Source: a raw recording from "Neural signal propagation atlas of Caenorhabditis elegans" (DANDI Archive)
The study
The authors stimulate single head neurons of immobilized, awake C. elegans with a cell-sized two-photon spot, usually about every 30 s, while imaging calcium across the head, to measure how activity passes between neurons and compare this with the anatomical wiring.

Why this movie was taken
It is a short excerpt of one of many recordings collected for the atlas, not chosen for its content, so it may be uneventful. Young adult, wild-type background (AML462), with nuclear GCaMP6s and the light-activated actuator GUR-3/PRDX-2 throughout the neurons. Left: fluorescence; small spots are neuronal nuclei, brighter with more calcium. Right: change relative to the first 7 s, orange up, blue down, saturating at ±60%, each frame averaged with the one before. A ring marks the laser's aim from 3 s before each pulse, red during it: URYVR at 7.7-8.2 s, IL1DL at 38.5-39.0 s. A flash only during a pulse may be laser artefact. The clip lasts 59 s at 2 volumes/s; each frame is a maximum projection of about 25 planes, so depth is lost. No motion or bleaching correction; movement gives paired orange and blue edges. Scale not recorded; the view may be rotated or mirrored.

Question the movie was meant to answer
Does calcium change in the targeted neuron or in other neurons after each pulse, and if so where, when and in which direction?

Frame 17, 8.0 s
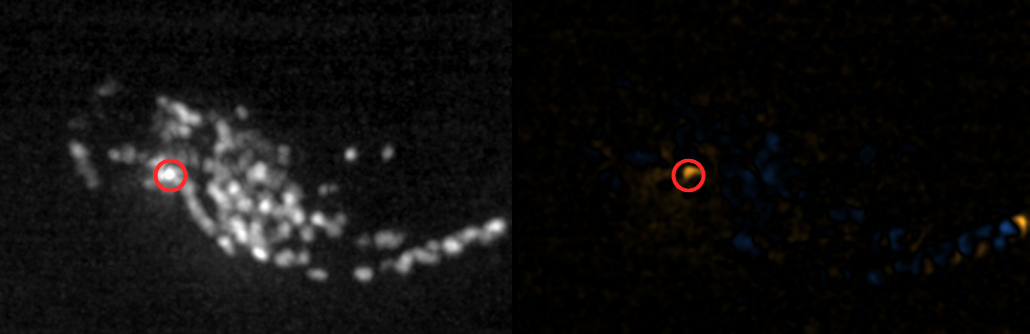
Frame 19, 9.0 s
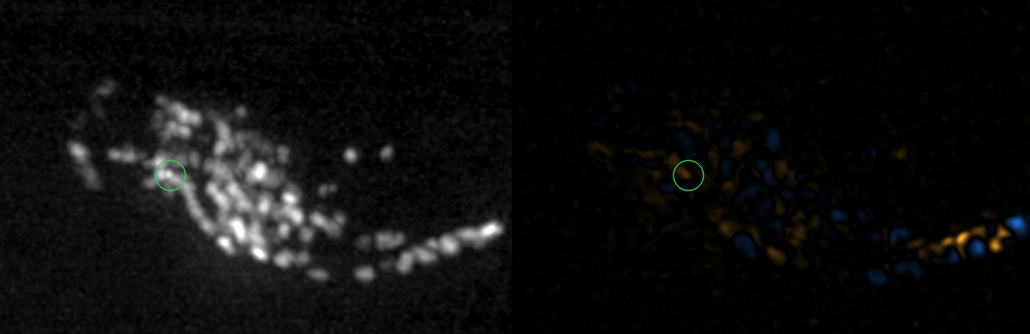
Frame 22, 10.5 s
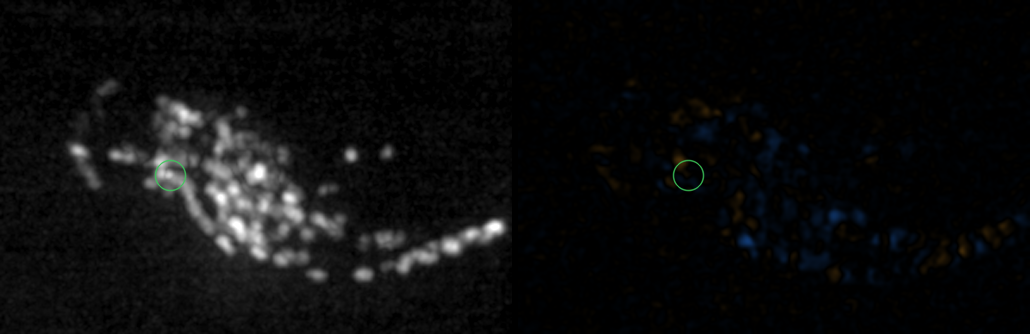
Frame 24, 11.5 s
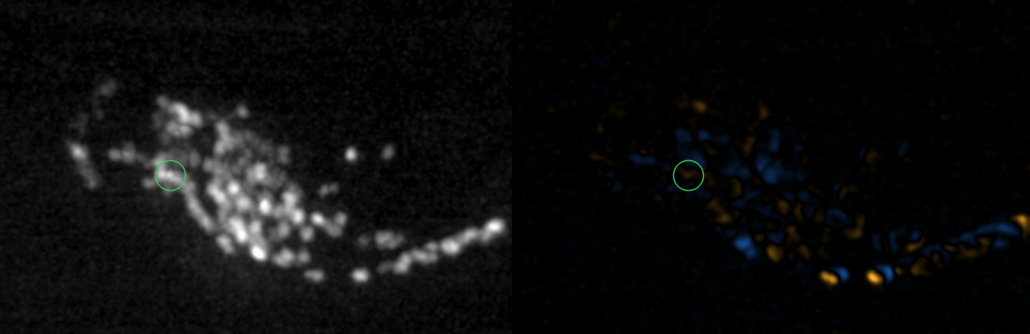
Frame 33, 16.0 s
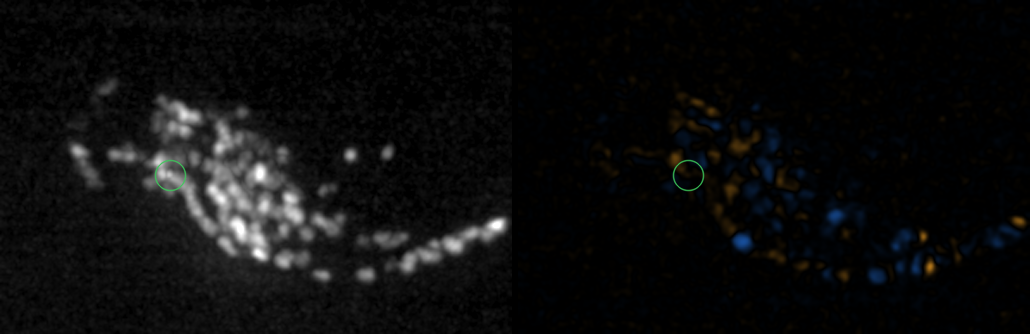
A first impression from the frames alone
Three separated neurons fall by more than half, one after another, and stay low. Seen: the ventral nucleus is low from about 5.5 s. The posterior nucleus is clearly low by 10-15 s, and the one beside the cord becomes distinct at about 18-21 s. The notes put them 55-65% down at the end, against about 10% for a typical nucleus. Each loss fills a compact nuclear shape and persists while neighbouring edge signals reverse with movement. Known: nuclear GCaMP6s can report slow, sustained changes of state, and groups of C. elegans interneurons switch activity together. Inference: these cells may share one spontaneous change of network state, with different delays or decay rates. The first fall precedes the URYVR pulse, so that pulse cannot have started the sequence. A lasting depth shift or unusual bleaching remains possible.

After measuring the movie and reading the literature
Three worm neurons dim and stay dim
In one immobilized worm, three well-separated nerve-cell nuclei out of 60 measured faded by about 60 to 70 percent over half a minute and stayed low to the end of the clip, most likely because calcium was draining away after earlier activity, but the cause and the claimed cell-by-cell order are not established.

The tests that would settle this cannot be run here: there is no red marker, no separate planes, no cell names and no recording before or after the clip. What can be said is narrower than the first reader's story.

Three of 60 nuclei, far apart in one worm's head, lose most of their signal: 69% (ventral), 64% (posterior) and 58% (beside the cord), against a median loss of 9% and a next largest fall of 41%. They flatten after about 40 s and stay low to the end. The light fades inside compact shapes, most cleanly in the ventral and posterior cells; average drift is at most 0.2 px and nearby nuclei change by a median of 0 to -19%. Losses do show a gradient across the head, as a slight tilt might give, but it predicts only 9-19% for these three. They are the extreme of a broader decline.

The order does not stand as described. The posterior cell is fitted with a delay of 0-4 s in either panel, the cord-side cell with 4-8 s, so one modest lag is supported. The ventral onset is hidden: most of that nucleus is clipped at first, and an immediate decay clipped the same way is fitted with the same false delay of about 5 s. The colour panel taken at face value does give ventral, posterior, cord-side at about 5, 8 and 11 s. But it compresses small changes, and correcting this removes most of those delays. The projection, clipping and damping could thus create the sequence; they are unlikely to create falls this large, though loss of depth leaves a depth shift possible.

Did the first pulse matter? The posterior cell, and less surely the ventral one, slope down before it, but their pre-pulse slopes are only 2nd and 4th of 60. For the cord-side cell the fitted onset brackets the pulse, so an influence remains possible.

A shared network state is untested at best. Short fluctuations of the three correlate at -0.50, -0.08 and +0.46, no more than distant pairs do by chance.

Elsewhere, falls over 40% occur in 3 of 5 other worms, and over 50% in 1 of 5; frames of that worm show nuclei dimming while others brighten. So slow dimming of single nuclei is not peculiar to this animal.

I read this as cells relaxing from earlier activity, spontaneous or evoked. The paper reports little spontaneous activity at this light level; coordinated slow states in immobilized worms are known (PMC7014571). What is left as new is one unnamed example, worth following only in the full, named recording.

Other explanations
Subsets of the 70%: (1) spontaneous shared command-state change, about 20%: coordinated states are known in immobilized worms, and a few nuclei rise; against, the paper reports very little spontaneous activity at this light level, and the covariation test gave no support. (2) Tail of a response to an earlier pulse, about 25%: pulses come about every 30 s; that pulse is outside the clip. (3) Unrelated declines in separate cells, about 25%.
Outside it: (4) Slow depth shift or tilt, about 15%: a spatial gradient exists (R2 0.20) and depth is lost; against, it predicts only 9-19% for these cells, spots do not broaden and sweep parity has no special effect. (5) URYVR pulse (7.7 s) causing or helping the falls, about 10%: the cord-side delay of 4-8 s brackets it, and ventral onset is undetermined; against, posterior fits 0-4 s and ventral slopes down before the pulse in both panels. Pulse timing alone cannot exclude it for the cord-side cell. IL1DL at 38.5 s cannot have started falls already near floor. (6) Bleaching, <3%: cell-specific, late in the recording, then stops. (7) Display artefact, <2% for the falls (posterior and cord-side are essentially unclipped); clipping and damping do distort onset order.

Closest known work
Nearest opened: PMC7014571 (passages): slow coordinated forward/reverse command states persist in immobilized worms in head, retrovesicular ganglion and cord. Same: separated neurons changing over tens of seconds without movement. Differs: named cells, whole recordings, no actuator. Left as new: only one unnamed example in the actuator strain under dim imaging.
PMC10632145 (opened): same dataset; low spontaneous activity and state-dependent variability; these decays not found in the passages read.
PMC13661047 (opened in passages): co-active head-neuron clusters; chemical stimuli, named clusters.
PMC11228852 (opened in passages): the strain; less active animals; nothing matching found.
PMC8439659, PMC13246447 (abstracts in searches only, not opened): population activity in moving worms; neural sequences in turns.

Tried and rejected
Strict onset sequence: not supported once the right panel's damping is calibrated and clipping simulated; the raw right panel alone does give that order. Lateral drift: rejected on average (<=0.2 px), although single-frame shifts reach 0.4-2.4 px, largest for the cord-side cell. Sweep-parity effect: none special. Global tilt: present but too small. Shared fluctuations: none beyond far-pair chance. Bleaching and imaging onset: rejected. Repeated frames: none (minimum mean frame difference 2.99). Scripts that stopped with errors in checks (a check partly) were rerun. Naming cells by position: not attempted. Literature searches found no paper on this exact decay.

